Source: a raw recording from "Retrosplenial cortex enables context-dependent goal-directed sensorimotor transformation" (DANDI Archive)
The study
Thirsty head-fixed mice learn to lick for water within 1 s of a 3 ms single-whisker deflection, but only during one of two background noises, alternating every 20 trials; licking after a tone is always rewarded. The authors ask how context changes cortical activity flow from sensation to movement.

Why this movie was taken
It is one of many sessions, including calcium-insensitive controls, and was not chosen for its content. Awake female mouse PB176 (C57BL/6, P88; jRGECO1a inferred); left dorsal cortex through cleared skull, widefield, no single cells. One dF/F panel: brighter means more population calcium, but blood volume and movement also alter brightness. Anterior right, lateral up, midline at bottom; top right corner is outside the brain. Pixels 27.8 µm, enlarged 2x. 0-29.85 s, 200 frames, each averaging 15 raw frames (about 0.15 s). Each pixel's 25th percentile is subtracted; black -3.1%, white +5.5%; no haemodynamic, motion or bleaching correction. Pink noise (whisker unrewarded): whisker deflections at 2.9 and 20.9 s; no-stimulus trials at 13.6 and 28.2 s; no lick responses recorded; other movements unlisted. Approximate atlas positions (x from left, y from top, %): whisker S1 (36,42), S2 (34,26), whisker M1/M2 (70,81), tongue/jaw M1 (74,52), retrosplenial (43,90).

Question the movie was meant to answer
Does cortical fluorescence change around whisker deflections, compared with no-stimulus trials and the periods between, and if so where and when?

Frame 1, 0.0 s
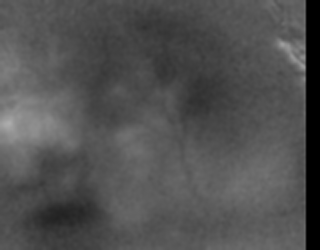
The dorsal cortex here is a set of connected areas in an awake mouse. A whisker deflection excites brainstem, then thalamus, then whisker S1 and S2, which project onward to whisker motor cortex; tongue and jaw motor cortex helps drive licking. In other work, S1 responds within tens of milliseconds and frontal activity follows, an order that these 0.15 s averages will largely blur. If the indicator is jRGECO1a, calcium entering active neurons brightens each pixel, pooling many cell bodies and much neuropil. Pink noise marks the deflection as unrewarded, so the experiment probes how far a sensory signal travels when licking brings no water.

Almost 3 s before the first deflection, the cortex is already uneven, as expected of ongoing activity in an awake animal. Posterior cortex, probably visual or neighbouring association areas, is raised, while a posteromedial patch behind the retrosplenial marker and a zone just behind and lateral to tongue/jaw M1 are low. Whisker S1 and S2 sit at low to middling levels, and medial frontal cortex around whisker M1/M2 is slightly higher. This pattern could reflect spontaneous activity, unlisted movement or blood volume, since haemoglobin absorbs light; one frame cannot separate them. Any evoked response must stand out from this shifting baseline.

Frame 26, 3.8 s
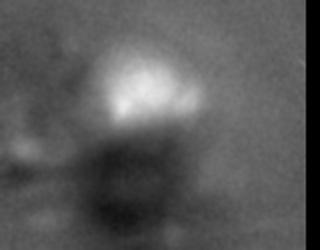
Whisker S1 and S2 brighten together within about 0.15 s of the deflection, the place and delay expected of a whisker response. At 3.0 s S1 rises from 1.6% to 2.9% and S2 from 0.8% to 2.4%, most at the posterior edge of S1; a modest rise near whisker M1/M2 follows at 3.2 s, and all of it fades by 3.6 s. In another whisker task, a deflection likewise excites S1 and S2 focally before frontal areas (PMC8285666). Ongoing activity keeps this uncertain: a focus lies between S1 and S2 at 1.2 s and another at tongue/jaw S1 at 1.8 s, S1 reaches 2.8% at 2.4 s, and cortex medial to it, probably limb or trunk, surges at 2.7 s, just before the stimulus.

At 3.8 s S1 fires again. After the lull at 3.6 s it jumps by 3.6% in one step, centred farther forward, while medial parietal and retrosplenial cortex fall. A 3 ms input should be over by then, so this is probably a separate event, spontaneous or driven by whisking or its sensory feedback; the brain's edge is still, which argues against a motion artefact. Suppression or increased blood volume could explain the medial drop.

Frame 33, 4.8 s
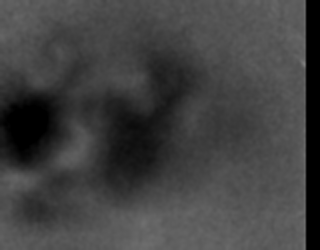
The activity in sensory cortex reaches frontal motor cortex at 3.9 s, then ends abruptly. As the focus ahead of S1 and S2 shifts forward to about tongue/jaw S1, a weaker band lights up between the tongue/jaw and whisker motor markers, near anterolateral motor cortex. This comes about 1 s after the deflection, so movement and its sensory feedback probably explain it better than direct relay from the whisker.

By 4.1 s most of the sensory and frontal signal has gone. S1 halves or more at each 0.15 s step, about as fast as jRGECO1a allows, since its signals halve in 0.11-0.18 s in some transgenic lines (PMC6181368); firing must therefore have nearly stopped at once. An oblique strip between S1 and frontal cortex outlasts it, fades, flares again at 4.7 s and vanishes by 4.8 s.

Posterior cortex, probably visual, brightens at 4.1 s and then falls well below baseline by 4.8 s, as does cortex medial and anterior to S1. Inhibition or extra blood could deepen these lows, but blood volume changes too slowly to explain the strip's loss. Such late, recurring swings are poorly time-locked to the deflection.

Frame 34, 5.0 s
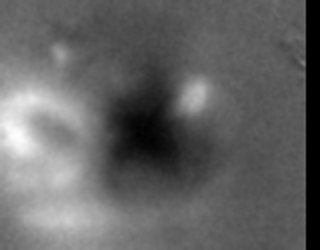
Posterior cortex swings from its deep low to strong activity within one 0.15 s step. Probable visual cortex, saturated dark at 4.8 s, is now the brightest area, and the rise extends medially toward posterior retrosplenial cortex. Synchronous firing after a quiet period, perhaps a rebound from inhibition or an arousal- or movement-related input, could explain it. The jump exceeds 6%, whereas in two calcium-insensitive control mice of this study the same territory never changes by more than 1.5% in a step; this favours a calcium signal over blood volume, which is too slow, or motion. A dimmer core within the active zone suggests that neighbouring areas are recruited unequally.

At the same time, a compact focus appears at about tongue/jaw S1, while cortex medial and anterior to whisker S1 stays deeply low. Whisker S1 and S2 do not join in. Two seconds after the deflection, this looks like spontaneous or movement-related activity rather than a whisker response.

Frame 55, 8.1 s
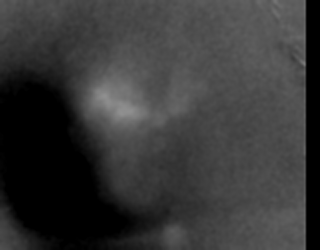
Whisker S1 and adjoining sensory cortex fire strongly without a listed stimulus. At 5.4 s, 2.5 s after the deflection, S1 jumps by almost 6% in one step and a saturating focus spans S1 and the cortex just ahead of it, reaching toward S2, while weaker signals appear between the two motor markers and along retrosplenial cortex. Self-generated whisking or touch could drive this sensory and frontal pairing, although whisker movement is not recorded here. It exceeds the 2.9% seen just after the deflection, so size alone cannot mark a whisker response; its centre also lies in front of the posterior S1 edge that rose most then. By 5.9 s S1 is low; a weaker rise at 6.6 s moves on to tongue/jaw S1 by 6.8 s and fades.

Posterior cortex quietens with S1 at 5.6-5.9 s, returns strongly by 6.3 s while S1 is deeply low, peaks at 7.5 s, then plunges below the display range at 8.1 s in one step, with the low reaching the retrosplenial border while S1 is moderately raised. Synchronous silencing of posterior networks, as in the earlier low, probably explains the speed, perhaps deepened by blood volume increasing after the preceding activity. A small displacement at the brain's edge ends just before the plunge, so movement may be linked to it, but the largely steady anterior cortex argues against a uniform motion artefact.

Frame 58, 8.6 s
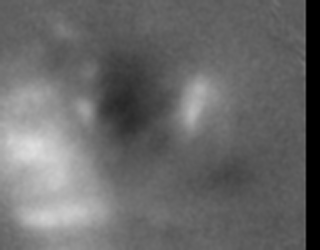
Posterior cortex, probably visual, is alternating as a unit between high and low activity. It recovers from its plunge at 8.2 s, drops below the display range again at 8.4 s and is strongly raised by 8.6 s, with posterior retrosplenial cortex following. Rhythmic synchronous firing and silence could do this; in other work, visual cortex of awake mice shows bouts of oscillation near 5 Hz that retrosplenial cortex shares (PMC12894671). These 0.15 s averages barely sample such a rhythm, so its true rate is uncertain. The 8.1 s low was thus one phase of a swing rather than lasting silence. The repeated falls of 4% or more per step are fast, but jRGECO1a signals can halve in 0.11-0.18 s in some transgenic lines (PMC6181368), so abrupt silence could produce them.

Sensory cortex follows a different course. Activity around S1 shrinks toward its posterolateral side and is low by 8.6 s, while a compact focus at about tongue/jaw S1 strengthens and elongates from 8.4 s. With no deflection nearby, spontaneous or movement-related activity is likelier.

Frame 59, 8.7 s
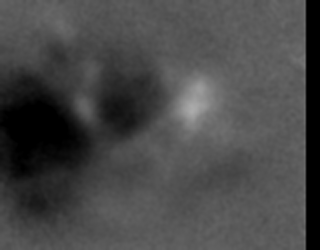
Posterior cortex, probably visual, falls silent together again: it drops from strongly raised to below the display range in one 0.15 s step. With the lows at 8.1 and 8.4 s, this makes an alternation about every 0.3 s, near 3.3 Hz, consistent with the rhythm suggested earlier. That is right at the sampling limit, so a faster rhythm could appear at this rate. Synchronous bursts and pauses, perhaps paced by thalamocortical loops, could explain it. A fall of roughly 7% in one step is steep even for the faster jRGECO1a lines, so a blood-related or optical part is not excluded, but the brain's edge is still and the calcium-insensitive controls show no posterior step above 1.5%. Posterior retrosplenial cortex falls less, placing the centre of the swing laterally.

The other areas do not follow. The tongue/jaw S1 focus stays active and becomes more compact, a small site just behind S1 persists more weakly, and S1 itself stays low. This regional independence argues against whole-field motion. With the deflection nearly 6 s past, ongoing activity is likelier than a whisker response.

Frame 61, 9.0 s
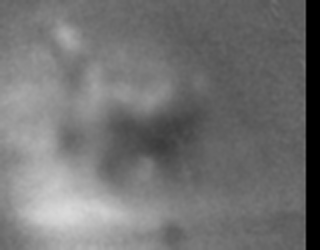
Posterior cortex stays silent for a second step, then rebounds together. The low, centred on probable visual cortex, deepens and widens at 8.9 s, reaching the posterior retrosplenial border, and by 9.0 s the same territory is raised, most strongly in posteromedial cortex behind the retrosplenial marker. The swing's peak thus lies more medially than its trough, suggesting that the recovery recruits association and retrosplenial areas unequally. Two consecutive lows also mean the strict 0.3 s alternation I described is not sustained: the rhythm may be slower, irregular, or distorted by sampling. Synchronous reactivation after a pause remains plausible, with motion or blood signals possibly adding to its size.

Sensory activity moves independently. The tongue/jaw S1 focus fades as cortex ahead of and lateral to S1 becomes active at 8.9 s; by 9.0 s this is a weaker band reaching back to S1, with parietal cortex medial to it low. A small posterolateral site, perhaps auditory, also rises. Without a deflection, this is probably ongoing or movement-related activity.

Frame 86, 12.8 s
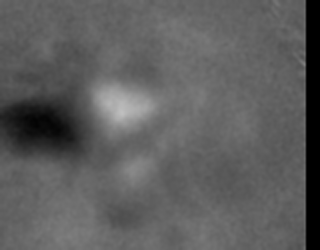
Whisker S1 fires strongly at 10.5 s and again at 12.8 s without a listed stimulus, each time while probable visual cortex is low, so ongoing activity can resemble a whisker response. S1 first shares a broad sensory and posterior rise at 9.3 s. Activity then condenses ahead of and between S1 and S2 at 9.6 s, spreads by 10.2 s into an arc that includes S1, peaks over S1 at 4.0% at 10.5 s and breaks into separate sites by 10.8 s. The anterior territory is low at 11.6 s; S1 returns at 12.2 s, gives way to an oblique strip at tongue/jaw S1 at 12.5 s, and peaks again at 2.8% by 12.8 s, with a weaker parietal site medial to it. Self-generated whisking and facial or limb movement could drive these exchanges, though the brain's edge stays nearly still.

Posterior cortex swings fast at first, low at 9.6 s, high at 9.8 s and low again by 10.1 s. It then changes more slowly: still low at 10.5 s, high from 10.8 to 11.9 s, low again from 12.2 s. It often opposes somatosensory cortex, hinting at competition or alternating arousal, but both are active at 10.8 s. Posteromedial cortex stays raised during the lateral low at 9.6 s, so the posterior territory does not always move as one.

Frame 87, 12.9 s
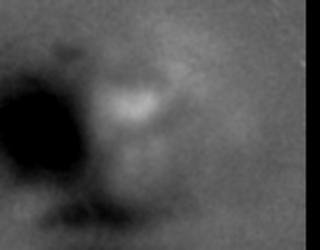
Probable visual cortex and the retrosplenial strip fall quiet together while whisker S1 stays active. The posterior low seen at 12.8 s deepens below the display range and spreads medially, and a small low near the retrosplenial marker grows backward along the midline. A posteromedial patch between them is largely spared, so these look like two linked regions rather than one spreading front. Shared thalamic drive or their reciprocal connections could synchronise such a pause. Territory newly engulfed drops by at least 3% in one step, fast for blood volume, though motion or optical effects may deepen it.

The S1 activity weakens slightly and its peak moves forward within sensory cortex, as a faint site appears anterolaterally, probably in face cortex, and the parietal site becomes diffuse. This opposite behaviour argues against uniform motion. Because it comes about 0.7 s before the no-stimulus trial, that trial's baseline is itself in mid-swing.

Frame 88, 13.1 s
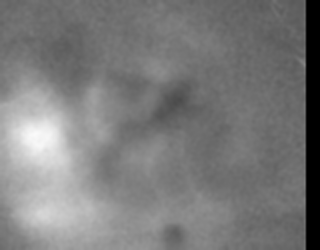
Posterior cortex fires together again, rebounding from its pause within one 0.15 s step. Probable visual cortex goes from below the display range to near its top, a rise of roughly 8% or more that is far too fast for blood volume alone. The peak lies almost where the trough was, unlike at 9.0 s, when recovery peaked more medially. This suggests that the same networks paused and then burst, perhaps through release from inhibition or a thalamocortical rhythm, though motion could add to the size.

The posteromedial patch that was largely spared by the pause now forms a second peak, and retrosplenial cortex recovers, so the rebound recruits more cortex than the pause did. Whisker S1 and the cortex just ahead of it lose their activity, leaving a weak band behind S1 and an oblique low toward tongue/jaw M1. This opposition again fits shifting internal or movement-related drive. It comes about 0.5 s before the no-stimulus trial, showing that large swings need no deflection.

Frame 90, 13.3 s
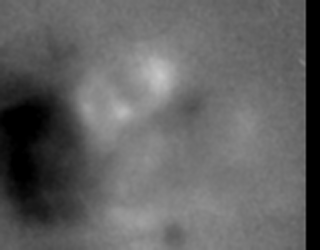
Posterior cortex shuts down again, but this time the pause has a direction. At 13.2 s the caudal margin of probable visual cortex goes quiet while the burst shrinks and shifts forward and slightly medially. By 13.3 s most of that territory has fallen, with the caudal core below the display range. A travelling wave of activity followed by inhibition could do this, though areas switching in sequence would look similar at 0.15 s. The drop takes about 0.3 s, easier for jRGECO1a than the earlier one-step falls, but its size leaves optical or motion contributions possible.

As visual cortex quietens, somatosensory cortex rises. Cortex just behind S1 strengthens at 13.2 s with brief medial parietal and anterior foci; by 13.3 s the main sites are near S1 and farther forward, probably in face or forelimb cortex, while a low persists behind tongue/jaw M1. This opposition comes about 0.3 s before the no-stimulus trial, so that trial too will begin mid-swing.

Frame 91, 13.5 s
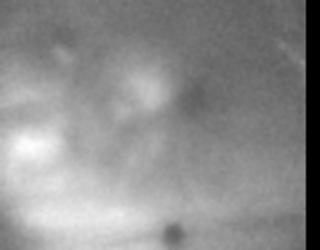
Posterior cortex bursts again, and this time retrosplenial cortex joins strongly. Probable visual cortex goes from below the display range to near its top in one 0.15 s step, peaking just medial to the caudal trough, while a continuous band of activity runs forward along the midline to the retrosplenial marker. Their reciprocal connections or shared thalamic drive could recruit both after the pause, though motion or optical signals may add to the size.

Troughs at 12.9 and 13.3 s and peaks at 13.1 and 13.5 s repeat about every 0.45 s, near 2.2 Hz. At this sampling rate, a rhythm of about 4.5 Hz would look the same, so the oscillation near 5 Hz that visual and retrosplenial cortex share in other work (PMC12894671) remains possible.

Somatosensory cortex quietens only partly: the anterior focus dims and broadens back toward S1, so opposition to posterior cortex is incomplete. A small posterolateral site, perhaps auditory, also appears. The no-stimulus trial thus starts near a spontaneous peak.

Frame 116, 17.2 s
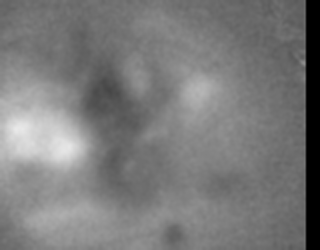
Somatosensory cortex, including whisker S1, is active soon after the no-stimulus trial begins, so activity of this kind needs no deflection. S1 reaches 3.2% at 13.8 s, about 0.2 s after trial onset, but from an already raised 2.2% and with the rise centred ahead of S1, unlike the posterior S1 rise after the deflection. A focus just ahead of S1 persists at 14.4 s, and by 16.2 s a wide territory peaks at 4.0% over S1 and extends to tongue/jaw S1. S1 then weakens and by 17.2 s is clearly low, while tongue/jaw S1 stays active. This could be a forward shift through the body map, or separate areas switching in turn. Self-generated whisking or facial and limb movement is a likely drive: the brain's edge is displaced at 13.8-14.1 s and 14.6-16.1 s, though motion could also add to the signal.

The retrosplenial surge has faded by 14.1 s. Probable visual cortex no longer pauses abruptly: it rises and wanes around 14.7, 15.7, 16.6 and 17.1 s without falling below baseline, so the fast alternation comes in bouts. It often opposes S1, most clearly at 17.2 s, perhaps through competing networks or changing arousal.

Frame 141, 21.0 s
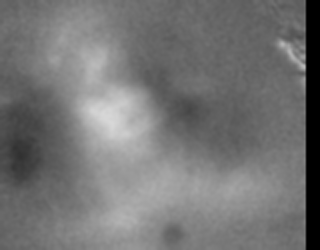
Whisker S1, S2 and medial frontal cortex jump together about 0.1 s after the second deflection, the best match so far to a whisker response. In one step S1 rises from 0.2% to 3.6% and S2 from -0.4% to 2.1%, most at the same posterior edge of S1 that rose most after the first deflection, while no other large S1 rise so far has centred there. A band reaches whisker M1/M2, whose 2.2% step is its largest so far, while tongue/jaw M1 stays low. That fits S1 and S2 passing the signal to whisker motor cortex without engaging licking areas, as might be expected in this unrewarded context.

The deflection lands on a quiet moment after much activity. Posterior, retrosplenial and medial frontal cortex rise together at 17.9 s and have collapsed by 18.5 s, perhaps with a change in arousal. S1 and the cortex ahead of it peak at 19.5 s and fall very low by 19.8 s. A site medial to S1, probably limb or trunk cortex, surges at 20.1 s, and S1 and anterolateral cortex rebound by 20.4 s, but S1 is back near baseline at 20.7-20.9 s, so no ongoing upswing explains the jump. The brain's edge moves in the same step, so movement, self-generated or provoked by the stimulus, may contribute. Probable visual cortex is low from 20.9 s, just before the jump.

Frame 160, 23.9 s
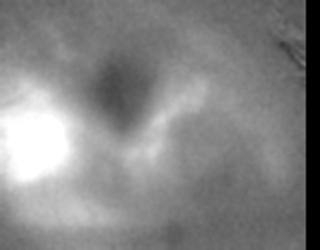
The whisker pattern gives way within 0.15 s to a saturating focus medial and anterior to S1, probably limb or trunk and parietal cortex. At 21.2 s that focus exceeds the display range while S1 and S2 decline; whisker and anterolateral motor cortex peak and tongue/jaw M1 is briefly raised. Displacement at the brain's edge peaks in the same frame and is gone by 21.6 s as the focus fades, so a body movement, perhaps startled by the deflection, probably contributes. About 0.9 s after the first deflection, medial parietal cortex fell instead, so the later phase is not a fixed whisker response.

S1 then fires again, reaching 4.4% at 22.1 s, too late for direct whisker input, and probable visual cortex rises with it rather than opposing it. By 22.9 s cortex at and just ahead of S1 is low, perhaps through inhibition or lost movement-related drive, while tongue/jaw S1 becomes strongly active, peaking at 23.1 s and later forming an oblique strip. Visual cortex builds through 23.4 s and exceeds the display range at 23.9 s, when posteromedial cortex, low at 23.4 s, joins the surge. This late phase looks spontaneous or arousal-related.

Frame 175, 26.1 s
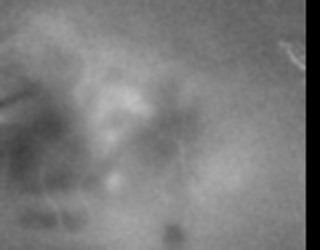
Whisker S1 fires again about 3.5 s after the second deflection and more strongly at 26.0 s, both too late for a direct whisker response. As the posterior surge begins to subside by 24.3 s, activity appears just anterolateral to S1, sharpens into foci at and ahead of S1 at 24.5-24.6 s, and is a compact focus reaching just ahead of S1 at 24.9 s. Self-generated whisking or touch could drive this; tongue/jaw M1 is low at 24.9 s, so frontal motor cortex does not follow as it did after the deflection.

By 25.4 s S1 is low while probable visual cortex surges again, brightest along its medial and forward border around a dimmer core. At 26.0 s S1, S2 and medial parietal cortex jump together, S1 to 4.0%, with a frontal rise between the motor markers, as visual cortex falls from 3.3% to 0.9%; it is below baseline by 26.1 s while the sensory activity wanes. Shifting arousal or competing networks could cause these exchanges, although joint activity at 24.9 s shows that opposition is not obligatory. Vessel outlines visible posteromedially from 25.5 s suggest that movement or blood signals contribute.

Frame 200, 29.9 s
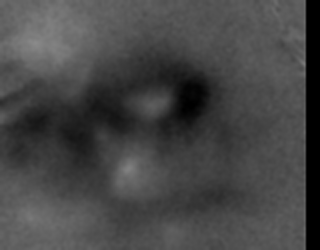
Whisker S1 and the cortex just ahead of it burst beyond the display range for a single 0.15 s step at 27.3 s, with a weak rise near whisker M1/M2. This comes over 6 s after the deflection and about 0.9 s before the no-stimulus trial. Self-generated whisking could drive it. It is larger than the rise at 21.0 s but centred farther forward in S1, so size and frontal pairing cannot identify a whisker response, though position may help. It follows a vast posterior pause at 26.7 s reaching toward retrosplenial cortex, perhaps deepened by movement or blood signals.

By 27.9 s S1 is low, and deeply so at 28.1 s, while sites near tongue/jaw S1 stay active. As the no-stimulus trial begins at 28.2 s, cortex between S1 and S2 and probable visual cortex jump; at 28.4-28.5 s tongue/jaw M1 and then medial frontal and retrosplenial cortex rise as the brain's edge is displaced. Movement without a deflection can thus accompany a frontal rise. About 0.5 s into the trial, S1 is middling and posterior cortex modestly raised. Visual cortex and S1 are then low together at 29.6-29.9 s, so their opposition is not fixed; a parietal focus ends the movie.

Two deflections amid such large spontaneous swings cannot prove a time-locked response, but the brief rise at the same S1 site after both is the best evidence for one.

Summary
Awake dorsal cortex combines sensory input with ongoing activity. Thalamus drives whisker S1 and S2, which project to whisker motor cortex, while internal state and movement also recruit these areas. Here the ongoing part dominated. S1 and S2 rose briefly about 0.1 s after each deflection (2.9 and 20.9 s), with a modest frontal rise after the first and a larger one with the second. Yet S1 also fired strongly at 3.8, 5.4, 10.5, 16.2, 22.1, 26.0 and 27.3 s, at times when a 3 ms input could not directly explain it. A site medial to S1, probably limb or trunk cortex, surged at 2.7, 20.1 and, most strongly, 21.2 s, the last with displacement of the brain's edge.

Probable visual cortex repeatedly paused and rebounded, most rapidly at 8.1-10.1 and 12.9-13.5 s, sometimes with retrosplenial cortex. It often opposed S1, but both were high at 22.1 s and low at the end. In two calcium-insensitive control mice, the same posterior site never changed by more than 1.5% in one step, against 6-8% here, so these swings are probably mostly calcium. Self-generated movement and arousal are probable drives; blood and motion signals may have altered their size.

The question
The movie answers this partly. Within about 0.15 s of both deflections, S1 and S2 rose together: S1 by 1.3% and S2 by 1.6% at 3.0 s, and by 3.4% and 2.5% at 21.0 s, fading over about half a second. Both rises peaked at the posterior edge of S1, and none of the other 37 large one-step rises in the S1 region peaked there. The second began from near baseline and came with the largest one-step rise of whisker M1/M2 in the movie, but the brain's edge moved too. In another session of this mouse, one deflection raised S1 by 1.8% and another by only 0.5%; four rewarded deflections in another calcium mouse raised it by 1.5-3.8%, and four in two control mice by no more than 0.3%.

Size alone does not separate evoked from ongoing activity. Joint S1-S2 jumps at least as large as that after the first deflection also came at 3.8, 5.4, 26.0, 27.3 and 28.2 s, the last as a no-stimulus trial began. S1 reached 3.2% just after the other no-stimulus trial began, and tongue/jaw M1 then medial frontal cortex rose after 28.2 s. The later phases differed between deflections. A brief whisker response in S1 and S2 is therefore likely, its frontal part uncertain. With two stimuli, and position compared only afterwards, averaging many trials is needed.

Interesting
1. Posterior cortex alternated about every 0.3 s around 8.1-8.7 s and every 0.45 s at 12.9-13.5 s, with the brain's edge nearly still, then stopped pausing until late in the movie. Synchronous thalamocortical bursts and pauses could explain these bouts, perhaps the oscillation near 5 Hz that visual and retrosplenial cortex share in other work (PMC12894671), aliased by averaging. I am fairly confident of the swings, but not of their rate. Raw frames and visual-thalamic recordings would test it.

2. Visual cortex and S1 often had opposite activity (12.9, 17.2 s), with exceptions (22.1, 24.9, 29.9 s). Over the movie they were almost uncorrelated (0.12), and weakly opposed (-0.34) once the whole-cortex average was removed, whereas they were tightly linked (0.82, 0.97) in the two control mice. Behavioural state may shift activity between networks. Confidence is moderate; whisker, face and pupil video would test it, followed by silencing one area.

3. The rises after deflections sat behind the centres of the spontaneous S1 bursts. A single deflected whisker may excite its own small part of the map, while self-generated whisking or touch recruits more of it. Confidence is low with two deflections; trial averages, single-whisker mapping and whisker video would test it.

